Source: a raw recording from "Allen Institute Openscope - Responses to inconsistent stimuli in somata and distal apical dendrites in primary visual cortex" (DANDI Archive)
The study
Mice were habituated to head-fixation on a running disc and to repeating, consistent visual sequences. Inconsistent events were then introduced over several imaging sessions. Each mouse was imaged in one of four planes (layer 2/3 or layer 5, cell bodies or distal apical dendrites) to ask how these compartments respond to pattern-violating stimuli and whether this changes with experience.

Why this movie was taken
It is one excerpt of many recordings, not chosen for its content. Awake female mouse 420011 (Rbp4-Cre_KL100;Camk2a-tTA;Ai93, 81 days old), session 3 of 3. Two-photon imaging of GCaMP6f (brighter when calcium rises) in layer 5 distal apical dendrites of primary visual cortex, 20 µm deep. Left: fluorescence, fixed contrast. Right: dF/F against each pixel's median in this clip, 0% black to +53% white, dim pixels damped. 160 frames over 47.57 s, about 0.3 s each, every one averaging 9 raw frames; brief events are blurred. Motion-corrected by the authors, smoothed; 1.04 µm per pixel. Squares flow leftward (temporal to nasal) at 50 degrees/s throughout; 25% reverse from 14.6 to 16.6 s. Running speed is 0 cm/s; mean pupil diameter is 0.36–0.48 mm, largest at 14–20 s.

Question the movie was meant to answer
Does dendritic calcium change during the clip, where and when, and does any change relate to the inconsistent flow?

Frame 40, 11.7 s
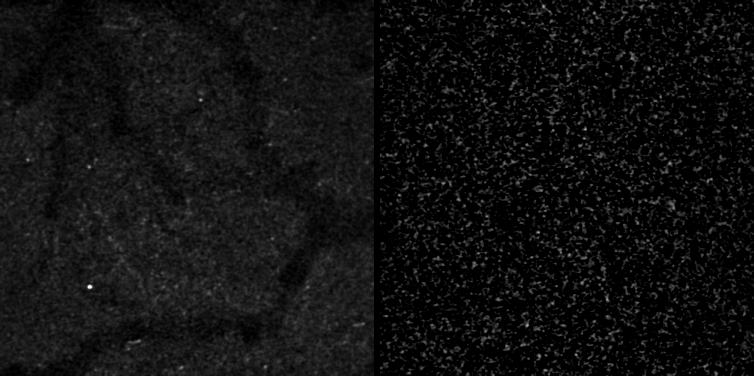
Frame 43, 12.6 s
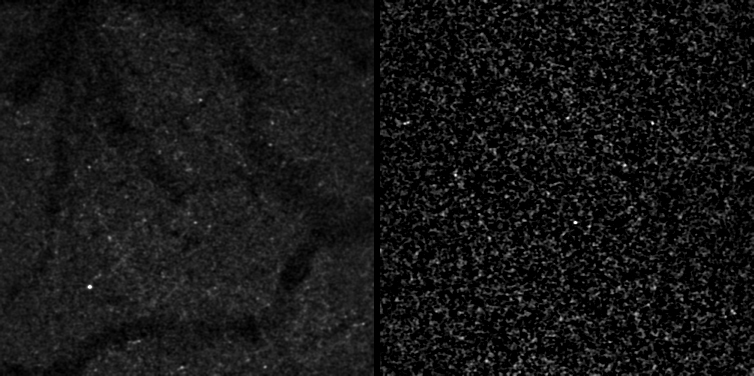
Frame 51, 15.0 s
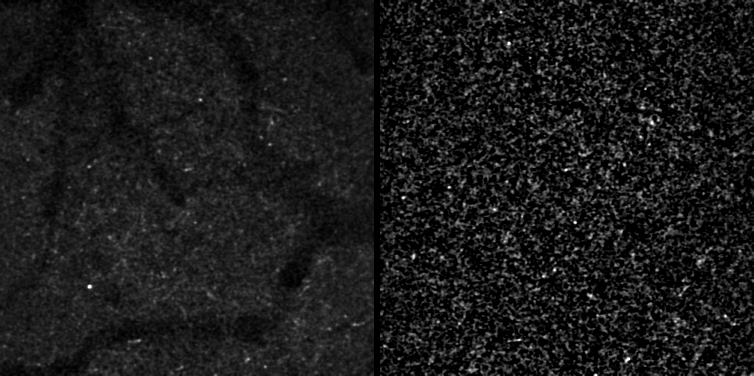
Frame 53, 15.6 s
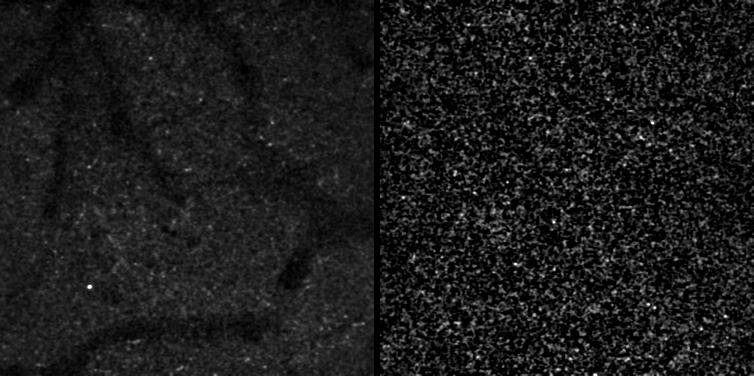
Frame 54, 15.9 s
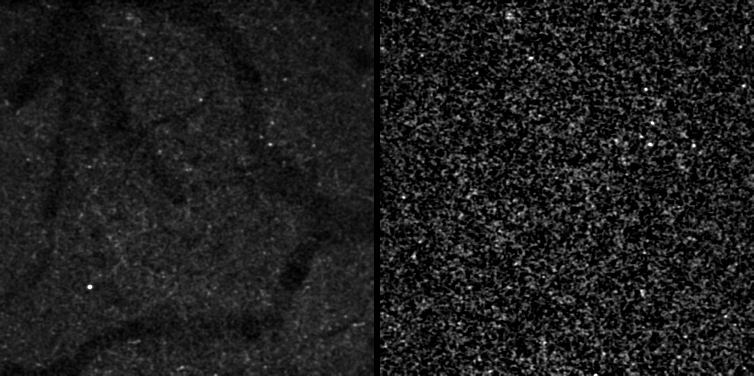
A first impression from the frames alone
The same tuft dendrite fires repeatedly with the same distant spots. The branch is a bright, beaded line at 36.5 s, gone at 36.8 s, and by the notes fires again at 42.5 s. Points on it and upper-neuropil sites rose together at 9.3 and 42.5 s. Repeated co-activation of separated in-plane pieces suggests one cell's tuft (inference). The 9.3 s event then reads as a weaker or partly visible version of the branch events. Established work reports few branch-confined tuft transients in this area, which favours a widespread event. None of the full branch-length events occurs during the reversal.

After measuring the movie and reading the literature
Separate dendrite pieces light up together, repeatedly
In the outermost layer of one mouse's visual cortex, a 34 µm dendrite piece and small spots up to about 0.14 mm away brightened together in three brief events, as expected, though not proven, if they belong to one neuron's branching tuft.

Two decisive tests cannot be run: tracing the pieces to one trunk and imaging the cell body. A same-field test on the previous day did not find the group. The co-activity is therefore seen in one group in one clip; the single cell is inferred.

Layer 5 neurons send a branched tuft to the cortical surface, so a thin optical plane cuts one cell into a line where a branch lies flat and dots where others cross. If calcium events spread through the tuft, these should brighten together. At 42.5 s an oblique branch right of a vessel is the brightest change in the movie, about 46% above local baseline, and four compact spots rise with it: one 35 µm away across the vessel, three 119 to 137 µm away toward the top margin. With the spots fixed from that frame, 3 of 4 rise at 36.5 s and 3 of 4 at 9.3 s. Two weaker branch events, at 23.9 and 27.2 s, have 1 of 4 spots above z 2, though the mean beats controls. At 14.7 s 3 of 4 rise, but so do many other spots (p=0.16), so that event is not specific.

Across these five held-out frames the four spots average z 1.9 to 2.4; none of 87 other active spots exceeds 1.6. A map omitting 42.5 s recovers the branch and three spots. Against this, the coupling is absent outside these few frames (r -0.07), the branch's decay tails lack spot signal, and different spots are missing at 9.3 and 36.5 s.

Could processing make it? Motion was at most 0.3 px and focus contrast ordinary. Smoothing of 0.9 px cannot link sites 35 to 137 µm apart. Averaging nine raw frames (0.3 s) hides order within a frame, so "together" means within 0.3 s. A 47.6 s excerpt gives few events, and fixing spots from one frame inflates their size there, hence the held-out tests.

The large events avoid the inconsistent flow (14.6 to 16.6 s). The 14.7 s rise just after its onset is a single trial with a concurrent pupil increase; the companion paper reports no layer 5 population response to counter-flow onset.

The nearest paper opened, PMC6974354, finds sibling layer 5 tuft branches in this area correlated at about 0.92, with fewer than 3% branch-specific transients. Nothing is new in kind. In the other three movies, 12 of 23 tested seeds show recurring distant partners and 11 do not, uncorrected. The source authors discuss discontinuous regions and few highly correlated pairs, but no passage read describes this group.

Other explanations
1. Two or more neurons firing synchronously (about 15%). FOR: untraced; unequal weights; population-wide activity does occur here (frame 50). AGAINST: the same few sites recur at 32, 81, 92 and 123 more than other active spots do. Number of cells is inferred under every reading.
2. Some spots belong to another structure, such as an axonal bouton of another cell (about 5%). FOR: they are point-like. AGAINST: nothing decisive.
3. Motion, focus or noise (under 2% for frames 143, 123 and 32; more for 81 and 92, which lie near the noise). AGAINST: motion, contrast and held-out tests.
4. Response to the inconsistent flow (under 3% for the two largest events, at 36.5 and 42.5 s, 20 s or more after the reversal ended). A weak branch rise at 14.7 s falls just after reversal onset, but many other spots rise too; one trial, so reversal and arousal (pupil 0.40 to 0.47 mm) cannot be separated.

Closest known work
Nearest: PMC6974354 (opened): same area, layer, compartment and awake state; widespread correlated tuft transients, r about 0.92, fewer than 3% branch-specific and mostly small. Differs: sparse labelling with reconstruction and faster imaging; here labelling is dense and identity inferred. What is left as new: nothing in kind, only this single untraced example.
PMC7001879 (opened): barrel cortex L1 events judged tuft-wide; pixels grouped by temporal covariance into putative arbors, with the caveat that two may be one neuron or one may be two synchronised neurons.
PMC11677229 (abstract only): tuft-wide calcium spikes tracked in barrel cortex L5 tufts.
PMC10192216 and PMC10860604 (opened): the source; see above.

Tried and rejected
Frame 50 (14.7 s) as a specific event of this group: dropped; p=0.001 against random sites but 0.16 against active spots. Motion and focus: rejected. Chance coincidence: rejected by matched sites, frame resampling (p<1e-5 over five frames), active spots and circular shift. Unequal recruitment as a firm finding: not kept. Same group the day before: not found; silence and a changed plane cannot be separated. Individual B-spot correlations fall to 0.10 to 0.16 without frames 142-144, 31-33 and 122-124, and the distal mean to r 0.24 without 32 and 123. Reversal-locked firing: one trial, not testable.

